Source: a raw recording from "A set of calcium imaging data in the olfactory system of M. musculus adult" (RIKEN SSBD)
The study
In vivo two-photon GCaMP imaging of the adult mouse olfactory system, from sensory neurons to mitral/tufted (M/T) cells, comparing activity during nasal airflow (natural breathing, artificial sniffs or continuous flow) and during odors at several dilutions.

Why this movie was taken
It is one of a series with two amyl acetate/valeraldehyde mixtures under continuous or periodic airflow. Here the label is read as mixture 'AAval' at 1:100000 (proportions unknown) with continuous airflow; the odor itself may be pulsed. The structures are inferred to be M/T dendrites in glomeruli. Both panels show the same 509 x 24 µm strip, 0.66 µm per pixel. Top: GCaMP fluorescence (brighter when calcium rises), lightly smoothed. Bottom: dF/F against the 41-46 s mean, blurred: black no change, red +30%, yellow +80%, white +150% or more, blue -25%, cyan -50%. There are 188 frames, 0.106 s apart, each the mean of 3 scans, covering 41.0-60.8 s of 315 s. Odor onset, the first of six, is put at about 48 s, inferred from other trials and not recorded. There is no motion or bleaching correction, so drift can mimic change. The recording was not chosen for its content and may be uneventful.

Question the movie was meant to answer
Does M/T-cell calcium change around this dilute mixture under continuous airflow, and if so where and when?

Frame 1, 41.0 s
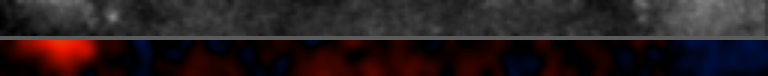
Mitral and tufted (M/T) cells, the bulb's output neurons, are probably being filmed here through their apical dendrites, each of which normally branches in a single glomerulus. There, axons of sensory neurons sharing one odorant receptor release glutamate. External tufted cells amplify that drive, while periglomerular and short-axon cells restrain it. M/T depolarization and spiking admit calcium, so GCaMP reports activity, smoothed over hundreds of milliseconds.

In other work, sensory neurons also respond to air pressure, so breathing imposes a rhythm on the bulb [PMC8007577]. Continuous flow should weaken that rhythm, and the experiment asks whether a very dilute amyl acetate/valeraldehyde mixture still shifts M/T calcium, upward or downward, and in which glomeruli.

About 7 s before the inferred odor onset, the dendrites are already unequally active. One patch near an end of the strip, some 40–50 µm across, averages about 15% above its own 41–46 s mean, and its core reaches 37%. That is small beside a typical mouse glomerulus (median about 78 µm [PMC12686850]), so it may be part of one tuft. The bright neuropil at the opposite end sits about 4% below its mean and the tissue between stays near baseline. Such a local rise suggests a spontaneous or airflow-driven burst shared by sister dendrites, but a single frame cannot exclude tissue movement.

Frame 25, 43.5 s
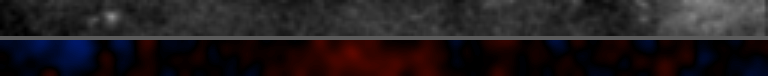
The M/T dendrites in the active patch have fallen quiet, so the high calcium at 41.0 s was the tail of a brief burst rather than a sustained state. Its GCaMP signal halves within about 0.3 s, lingers a few percent high and reaches its mean by 41.7 s. It rises weakly again, by under 10%, at 42.6 s and is slightly below the mean by 43.5 s. Probably the glomerular drive stopped and the dendrites pumped out and buffered their calcium. The final dip need not mean inhibition, because bursts inside the 41–46 s window raise the reference.

The small bright structure beside the patch stays in place, which argues against a sideways shift, although a slight shift in depth could still contribute. A different set of dendrites is now becoming active: a central stretch about 80 µm long, roughly midway along the strip, rises together by 6% on average and up to 12%. The bright neuropil at the far end stays within a few percent of its mean. These dendrites therefore fluctuate locally, glomerulus by glomerulus, before the inferred odor onset, and an odor response will have to outlast or exceed such bursts.

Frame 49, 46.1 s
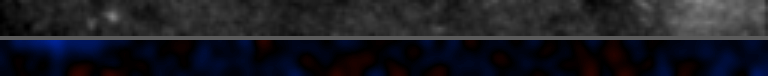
The M/T dendrites stay mostly at rest before the inferred odor onset, with only weak, brief calcium fluctuations. The central stretch that was rising at 43.5 s peaks at 43.8 s, about 8% above its mean on average and 16% at its core, over roughly 80 µm, and is back at its mean by 44.0 s. At 45.7 s a different stretch, nearer the bright neuropil, rises faintly by about 4% and is back near its mean by 46.1 s. The central rise has the length of one glomerulus, so a short volley of spontaneous or airflow-driven input is possible. The fainter rise could be no more than noise or a slight focus change, as could the shallow dip across most of the strip around 44.8–45.2 s.

The patch that burst at 41.0 s does not fire strongly again. It wavers around its mean, then sits about 3–5% below it from 44.9 s, still so at 46.1 s. Since the burst inflated that mean, this probably marks quiet dendrites rather than active inhibition.

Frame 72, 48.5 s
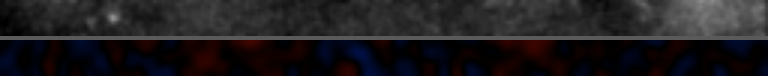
The M/T dendrites in the patch active at 41.0 s fire a second brief burst, just before the inferred odor onset. The patch goes from slightly below its mean at 46.9 s to about 12% above it on average and 24% at its core at 47.4 s, stays nearly as high at 47.7 s, lingers a few percent high until 48.3 s and is at rest by 48.5 s. The recurrence over the same 50 µm or so suggests sister dendrites of one glomerulus sharing excitation, perhaps spontaneous or airflow-driven input amplified by external tufted cells.

The timing argues against an odor response, though the onset is only inferred. Movement in depth looks less likely than local firing: the small bright structure beside the patch changes no more than its usual flicker as the burst rises, and the far-end neuropil dips just as much when the patch is silent, at 46.2 s, so the two do not move together.

Elsewhere, the central stretch that rose at 43.8 s brightens faintly at 46.3 s and does not last. By 48.5 s no sustained odor response has appeared.

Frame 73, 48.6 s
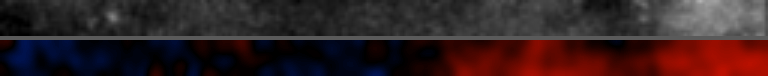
M/T dendrites toward the bright end of the strip abruptly raise their calcium, the first candidate odor response. Between 48.5 and 48.6 s, GCaMP goes from near its mean to about 19% above it in the bright neuropil (at least 70 µm, cut by the edge of the strip) and 12% in a neighbouring stretch of about 100 µm, with a weaker gap of about 7% between them. This would suit separate glomeruli driven together, with sparser dendrites between; the neighbouring stretch is long enough to hold more than one. The timing, about 0.6 s after the inferred onset, fits odor reaching the receptors and sensory axons delivering a synchronous glutamate volley, probably amplified by external tufted cells.

The patch that burst earlier does not join in and sits about 3% below its mean, while the middle and central neuropil stay at theirs. That could reflect glomerular selectivity or lateral inhibition, but the dip is no deeper than earlier ones. So local a change within one frame could also come from a tilt or focus shift, so persistence will be the test.

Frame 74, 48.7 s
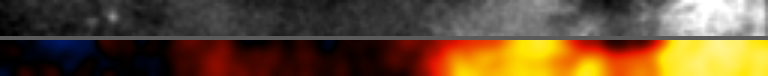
M/T dendrites toward the bright end now respond far beyond any earlier fluctuation, making an odor-driven volley the best explanation. In about 0.1 s, GCaMP climbs from roughly 19% to 100% above its mean in the far-end neuropil and from 12% to 60–65% in the neighbouring stretch, with its core near 80%. The rise also shows in raw fluorescence while the tissue keeps its place, so the tilt or focus shift I considered is now unlikely to be the main cause.

Such steepness suggests synchronous sensory glutamate release followed by dendritic spiking, probably boosted by external tufted cells; GCaMP's cooperative calcium binding would exaggerate it. The gap between the two stretches brightens less and unevenly, consistent with a border between glomeruli.

A third group, in the middle neuropil, begins to respond: GCaMP there averages about 8% above its mean and reaches 15%, several times its earlier flicker. The earlier bursting patch stays at or slightly below its mean, supporting glomerular selectivity without proving inhibition.

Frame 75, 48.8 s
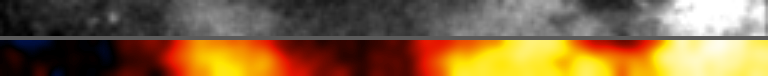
The third group of M/T dendrites, in the middle neuropil, fires fully about 0.15 s behind the other two. Over roughly 70 µm, about one glomerulus, GCaMP jumps from 8% to about 50% above its mean, nearly 80% at its core, and raw fluorescence brightens too.

The lag could mean that this glomerulus's receptor binds the mixture less strongly, so its sensory axons take longer to drive the dendrites to threshold. In other work, odor-evoked onsets in glomerular-layer neurons spread over about 150 ms, depending mainly on the glomerulus [PMC6397951], so a lag of this size is ordinary. Excitation spreading from the earlier glomeruli seems less likely, because the roughly 90 µm central stretch between them rises only weakly, by about 14%.

Calcium still climbs in the first two stretches, but by less than in the previous step: the far end reaches about 125% and its neighbour about 80%. Calcium entry is probably still outpacing removal there. The earlier bursting patch stays at its mean, so recruitment remains selective.

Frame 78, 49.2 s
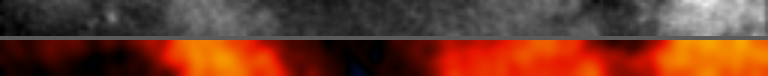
The M/T dendrites' calcium rise is brief: all three groups peak and are falling within about half a second of its start. The bright-end groups peak at 48.8–48.9 s and then fall, while the middle group peaks one frame later, at about 90% on average and 120% at its core. By 49.2 s the far end, its neighbour and the middle group stand at roughly 54%, 34% and 40% above their means. The middle group's response is strong despite its lag, so weak receptor binding is not the only reading; slower sensory input or later dendritic spiking fits as well. Peak percentages cannot rank the glomeruli, because the uncorrected detector offset shrinks dimmer ones more.

So steep a fall suggests that spiking nearly stopped while pumps and buffers removed calcium. Periglomerular inhibition of dendrites and sensory terminals could end the volley, but so could a short odor pulse.

The earlier bursting patch rises by about 8%, or 21% at its core, at 49.0 s and is fading by 49.2 s. That is no more than its spontaneous bursts, so its recruitment remains unproven.

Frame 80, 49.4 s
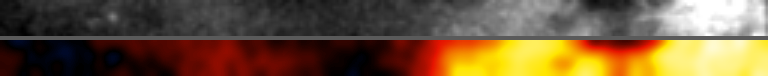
The M/T dendrites at the bright end fire a second volley before calcium from the first has cleared, so the response I called brief at 49.2 s was only its first cycle. GCaMP turns upward by 49.3 s, and by 49.4 s it averages about 117% above its mean in the far-end neuropil and 77% in the neighbouring stretch, almost back to the first peaks. Leftover calcium and indicator signal probably add to this height, so the second volley may involve fewer spikes than the first.

The upturns are about 0.6 s apart. Residual breathing could pace them, but anesthetized rodents usually breathe faster, at 2–4 Hz [PMC7378796], and these dendrites showed no such cycle before the odor. Pulsed odor delivery, or alternating external tufted bursts and periglomerular inhibition, are alternatives. A single short odor pulse ending the response now seems less likely.

The middle group keeps falling, to about 12%, so it is not yet re-excited. It lagged before and may still follow. The earlier bursting patch is at its mean.

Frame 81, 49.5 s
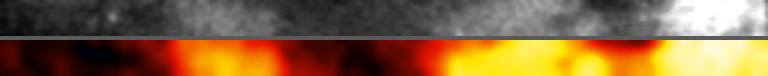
The middle group of M/T dendrites now fires its own second volley, again about 0.15 s behind the bright-end groups. Over the same 70 µm or so, GCaMP jumps from 12% to about 47% above its mean, 70% at its core, and raw fluorescence brightens, while the tissue on either side rises little. Its drive therefore looks like a shared rhythm arriving late.

All three groups repeating about 0.6 s apart, in the same order, favours a common input over each glomerulus cycling independently. Nothing recorded here identifies that input. Residual breathing is one candidate, but the far-end dendrites showed no steady rhythm before the odor, although they pulse with each artificial sniff in companion recordings. A structured odor pulse or synchronised glomerular circuits fit as well. The repeated lag suggests a stable difference, perhaps in receptor sensitivity, when odor reaches those sensory neurons, or the mix of early tufted and later mitral dendrites. Two cycles at this frame rate cannot separate these.

Calcium at the bright end is at its second peak, about 122% in the far-end neuropil, equal to the first. The earlier bursting patch stays near its mean.

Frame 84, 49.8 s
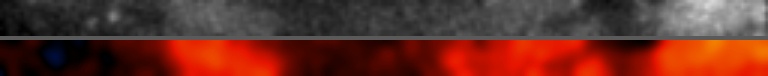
The M/T dendrites end their second volley as abruptly as the first, and the middle group again peaks about one frame behind. GCaMP is already falling at the bright end by 49.6 s, as the middle group peaks at about 76% above its mean, 110% at its core. All three groups then drop together, and by 49.8 s they average about 43% in the far-end neuropil and 27–28% in the other two. The lag therefore holds at the peak as well as the onset.

A loss of more than half the signal in about 0.3 s suggests that spiking nearly stopped, leaving pumps and buffers to clear calcium. The bright-end groups are already below the trough between the volleys, so calcium is not building up across cycles. That fits phasic drive, with periglomerular inhibition perhaps sharpening each ending. If the 0.6 s interval holds, a third volley should start near 49.9 s and peak at the bright end near 50.1 s.

The earlier bursting patch stays near its mean, without clear inhibition.

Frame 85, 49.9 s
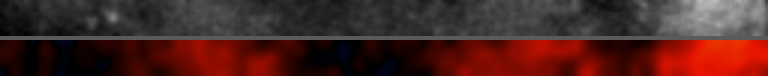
The M/T dendrites keep clearing calcium from the second volley, and no third has begun, although a 0.6 s interval would have started one about now. In about 0.1 s, GCaMP falls from roughly 43% to 29% above its mean in the far-end neuropil and from 27–28% to about 15% in the other two groups. The bright-end groups never fell this low between the volleys, so calcium is still not accumulating. The second volley may simply have run its course without renewed sensory drive, or under stronger periglomerular inhibition.

The middle group has halved in each of the last two frames, as fast as after the first volley, so its dendrites probably stopped spiking both times and left clearance to set the pace. The central tissue between the middle and neighbouring groups also drops, from about 9% to its mean. That could be less out-of-focus light from active glomeruli, the end of its own weak recruitment, or a small focus shift. The earlier bursting patch stays near its mean.

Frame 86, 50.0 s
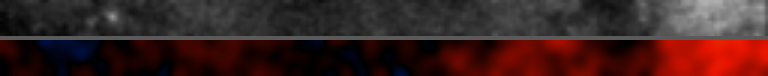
The M/T dendrites at the bright end nearly stop losing calcium while the middle group continues to clear its own. The far-end neuropil holds near 26% above its mean after falling about 14 points in the previous step, and the neighbouring stretch slips to about 11%, losing only half as much as before. Simple decay would not halt so suddenly, so renewed calcium entry probably now balances removal there. That could be the first sign of a weak third volley, which a 0.6 s interval would bring to its peak near 50.1 s, or a tonic odor drive holding calcium above rest; one flat step cannot tell them apart.

The middle group drops from about 14% to 5%, below its level before the second volley. Its continued fall fits the short lag seen in both earlier cycles, and shows that its dendrites can almost fully reset between volleys. The earlier bursting patch dips slightly in part, within its usual flicker.

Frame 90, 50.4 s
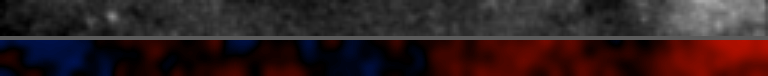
The M/T dendrites do not fire a full third volley; the response fades instead. At the bright end, GCaMP holds near 26% above its mean until 50.2 s, then slips to about 16% by 50.4 s, while the neighbouring stretch edges from 11% to 13% at 50.2 s before sinking to about 8%. This shoulder comes when a third cycle at the 0.6 s interval would peak, so it may be that cycle, too weakly driven to recruit sister dendrites together. Unsynchronised spiking that briefly balanced calcium removal would look the same.

The shoulder neither proves nor rules out regular pacing, but it shows that the drive has collapsed. The end of an odor pulse, receptor adaptation or growing periglomerular inhibition could each explain that.

The middle group stays at its mean throughout, so if there is a third cycle it does not reach these dendrites. The earlier bursting patch sits about 4% low. Mild inhibition is possible, but that dip is within the earlier range.

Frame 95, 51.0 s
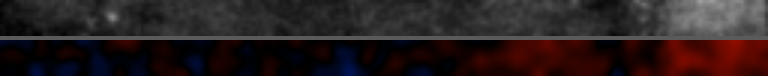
The M/T dendrites at the bright end stop fading and hold a low calcium plateau instead of firing another volley. GCaMP stays roughly 12–16% above its mean in the far-end neuropil and 6–7% in the neighbouring stretch, so the fade I described at 50.4 s has largely levelled off. Both groups cleared most of their signal within about 0.3 s after each volley, so leftover calcium alone is an unlikely cause. Weak, unsynchronised spiking under continuing odor drive could sustain it, as could slower calcium clearance; a slight focus drift cannot be excluded at this size.

A 0.6 s rhythm would have brought another peak near 50.7 s, but neither group shows one beyond its noise, so any pacing has stopped or no longer recruits them.

The central stretch rises by about 6% at 50.6 s and is back at its mean by 51.0 s, while the middle group stays at rest. The earlier bursting patch goes from about 4% low to 7% high at 50.7 s, then settles. That rebound is within its usual flicker and argues against lasting inhibition.

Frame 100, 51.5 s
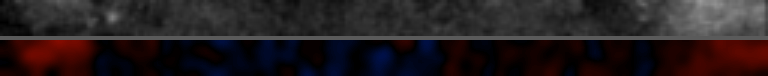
The M/T dendrites in the earlier bursting patch fire again while the odor-responsive groups fade, so this glomerulus probably follows its own drive. GCaMP there goes from slightly below its mean at 51.2 s to about 11% above on average at 51.3 s, 15% at 51.4 s, with 34% at its core, and 9% by 51.5 s. The size, extent and brevity match the bursts before the inferred odor onset.

The far-end neuropil does not dip, and raw fluorescence brightens across the patch while the small bright structure beside it keeps its place and brightness. Movement is therefore an unlikely explanation. External tufted bursting shared among sister dendrites is plausible; a delayed or odor-offset response is possible, but similar bursts occurred earlier.

The far-end group holds 9–13% until 51.4 s and eases to about 8% by 51.5 s, while its neighbour sinks to about 1%, so the plateau I described at 51.0 s outlasts the middle and neighbouring groups only at the far end.

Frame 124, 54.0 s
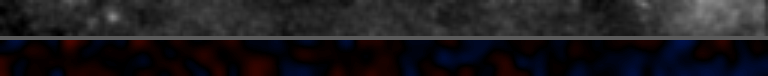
The odor-responsive M/T dendrites return to rest while other dendrites burst, so activity no longer follows the pattern of the two volleys. The far-end neuropil, about 8% high at 51.5 s, first touches its mean at 51.9 s, averages about 3% high until 53.1 s and is slightly below its mean at 54.0 s. Its weak drive has probably ended, although changes this small could be focus drift.

From 53.2 s to 53.8 s a stretch of roughly 80 µm stays about 8–11% above its mean, with its core up to 19%, and raw fluorescence brightens too. It lies between the middle and neighbouring groups, in the same central tissue that rose at 43.8 s and barely joined the volleys, so it is probably a separate glomerulus. It is quiet at 54.0 s.

The earlier bursting patch goes from slightly low at 53.2 s to about 12% high, 23% at its core, at 53.6 s, then is at rest by 53.9 s. The central stretch is active well before and after this burst, so the two probably follow separate drives. This repeat favours local bursting or airflow-driven input over a delayed odor response.

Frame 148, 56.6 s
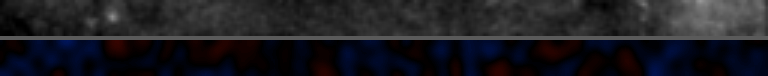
The M/T dendrites return to scattered brief bursts, with no sign that the odor volleys resume. At 54.5 s the far-end group and its neighbour rise together by only 3–4%, then return near or slightly below their means by 54.9 s. That could be a faint shared sensory input, but noise or a focus shift could produce so small a change.

The earlier bursting patch is weakly high, by about 3–5%, at 54.8 s and again at 55.5–55.7 s, and is at rest by 55.9 s. The central stretch of roughly 80 µm rises about 6% at 55.5 s and again by about 7% at 56.1–56.3 s, up to 14% at its core, and brightens in raw fluorescence. By 56.6 s it is quiet too. Each time it occupies the same tissue that burst at 53.2 s, clear of the middle group, which supports a separate glomerulus.

The patch and the central stretch coincide once and fire apart the other time, so local bursting or glomerulus-specific airflow input seems likelier than one common rhythm. The slight far-end dip does not establish inhibition.

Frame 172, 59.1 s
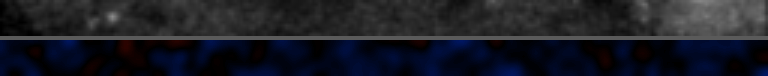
The M/T dendrites keep to scattered, weak local bursts, and the groups that fired the odor volleys do not resume. The central stretch is only about 3–4% high at 57.0–57.3 s and again at 57.9–58.1 s, and is quiet by 58.3 s. Its position matches the tissue that burst at 53.2 s, which modestly supports a separate local source.

The earlier bursting patch sits about 5% low at 57.3–57.9 s, reaches about 6% high, 14–16% at its core, at 58.2–58.3 s and is back at or below its mean by 58.4 s. Raw fluorescence brightens while the small bright structure keeps its place, so movement is unlikely to explain it. The preceding low probably marks silent dendrites.

In slices, single external tufted cells burst about 2–3 times a second, far faster than these events recur, whereas mitral cells burst roughly 0.3 times a second [PMC5776129]. Shared slow mitral depolarizations, or occasional synchronisation of sister tufted cells, therefore fit better than single intrinsic tufted bursts. By 59.1 s much of the strip is about 2–3% below its mean, but bleaching or focus drift could mimic inhibition.

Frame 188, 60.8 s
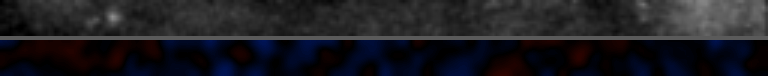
The M/T dendrites end the movie in weak, local bursts, and the far-end group that led the odor volleys stays about 2–3% below its mean. The earlier bursting patch fires its clearest burst since 53.6 s: it is about 3% high at 59.6 s, reaches 10% on average and 26% at its core at 59.8–59.9 s, fades by 60.0 s, dips at 60.2 s and wavers near its mean afterwards. The central stretch rises only about 3% at 59.6 s, is quiet at 59.9–60.1 s and rises again by about 4%, in a small part of its length, at 60.2–60.3 s. Their near-alternation could mean mutual inhibition through short-axon cells, but more probably reflects independent drives, since both are slightly high at 59.6 s and their activity is uncorrelated outside the volleys.

Much of the strip returns to its mean or above at 59.6 s, so steady bleaching or lasting inhibition cannot explain the low at 59.1 s.

Overall, the dilute mixture probably evoked two brief volleys in three dendritic groups, then a weak far-end plateau. Repeated odor onsets would be needed to confirm that.

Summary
Mitral and tufted (M/T) cells carry odor information out of the bulb. Sensory axons excite their dendrites in glomeruli, external tufted cells typically amplify that drive and periglomerular cells restrain it; GCaMP here reports only the resulting dendritic calcium. From 41.0 to 48.5 s the presumed dendrites were mostly quiet, apart from brief bursts in one patch of about 50 µm (41.0, 47.4 s) and a weaker one in a central stretch (43.8 s). At 48.6 s two groups toward the bright end began a steep rise, and a middle group followed about 0.15 s later. They peaked at about 80–125% above their means, fell by 49.2 s, and fired again from 49.3–49.5 s to about the same heights. By 49.8 s calcium was dropping fast, probably because spiking had nearly stopped. No full third volley followed, only a shoulder at the bright end at 50.0–50.2 s. The far-end group held a weak plateau near 10–15% until about 51.4 s and was near rest by 51.9 s. Scattered local bursts then continued to the end.

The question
The movie answers partly. M/T calcium clearly changes: two brief volleys occur in three groups, from 48.6 to about 49.9 s, followed by a weak far-end plateau until about 51.4 s. The frames at 48.7, 48.8, 49.4 and 49.8 s show this best; the 60.8 s frame shows the return to rest. The volleys far exceed earlier fluctuations, brighten raw fluorescence and leave the tissue in place, so movement is an unlikely main cause. A companion continuous-flow trial with the other mixture shows the same two volleys in the same groups, starting at the same 48.6 s. That ties them to the stimulus rather than to chance, though odor onset, mixture identity and airflow mode remain inferred, and no odor-free trial was available. Lasting suppression is not established.

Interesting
1. The response comes as two volleys about 0.6 s apart, with at most a weak shoulder in place of a third. Residual breathing is a doubtful pacemaker: in the companion trials with artificial sniffs the bright-end dendrites pulse every 0.6 s even before the odor, but here they show no such rhythm, and both continuous trials are in phase. A structured odor pulse, or local excitation and inhibition, could set the interval. I am confident of the two volleys, unsure of the cause. Record respiration and odor concentration together, then block GABA receptors locally.

2. The middle group lags by about 0.15 s in both volleys, and by a similar 0.1–0.2 s in the companion trials. It may receive later sensory input or contain more late-firing mitral dendrites; glomerulus-specific onsets spread over about 150 ms elsewhere [PMC6397951]. I am fairly sure of the lag, though it is only one or two frames. Image faster, with a second indicator in sensory axons and a range of concentrations.

3. The patch that barely joined the volleys bursts before and after them (41.0, 47.4, 51.4, 53.6, 59.9 s, more weakly at 58.2 s), and a central stretch of about 80 µm between the middle and neighbouring groups bursts at other times (43.8, 53.2–53.8, 56.2 s). Synchronised external tufted cells, slow mitral bursting or glomerulus-specific airflow input could drive them. I am fairly sure of the bursts, since they brighten raw fluorescence without shifting the tissue; those in companion trials fall at different times, so they are probably not odor-locked. Stop the airflow, block glutamate receptors, and image a calcium-insensitive reference fluorophore.

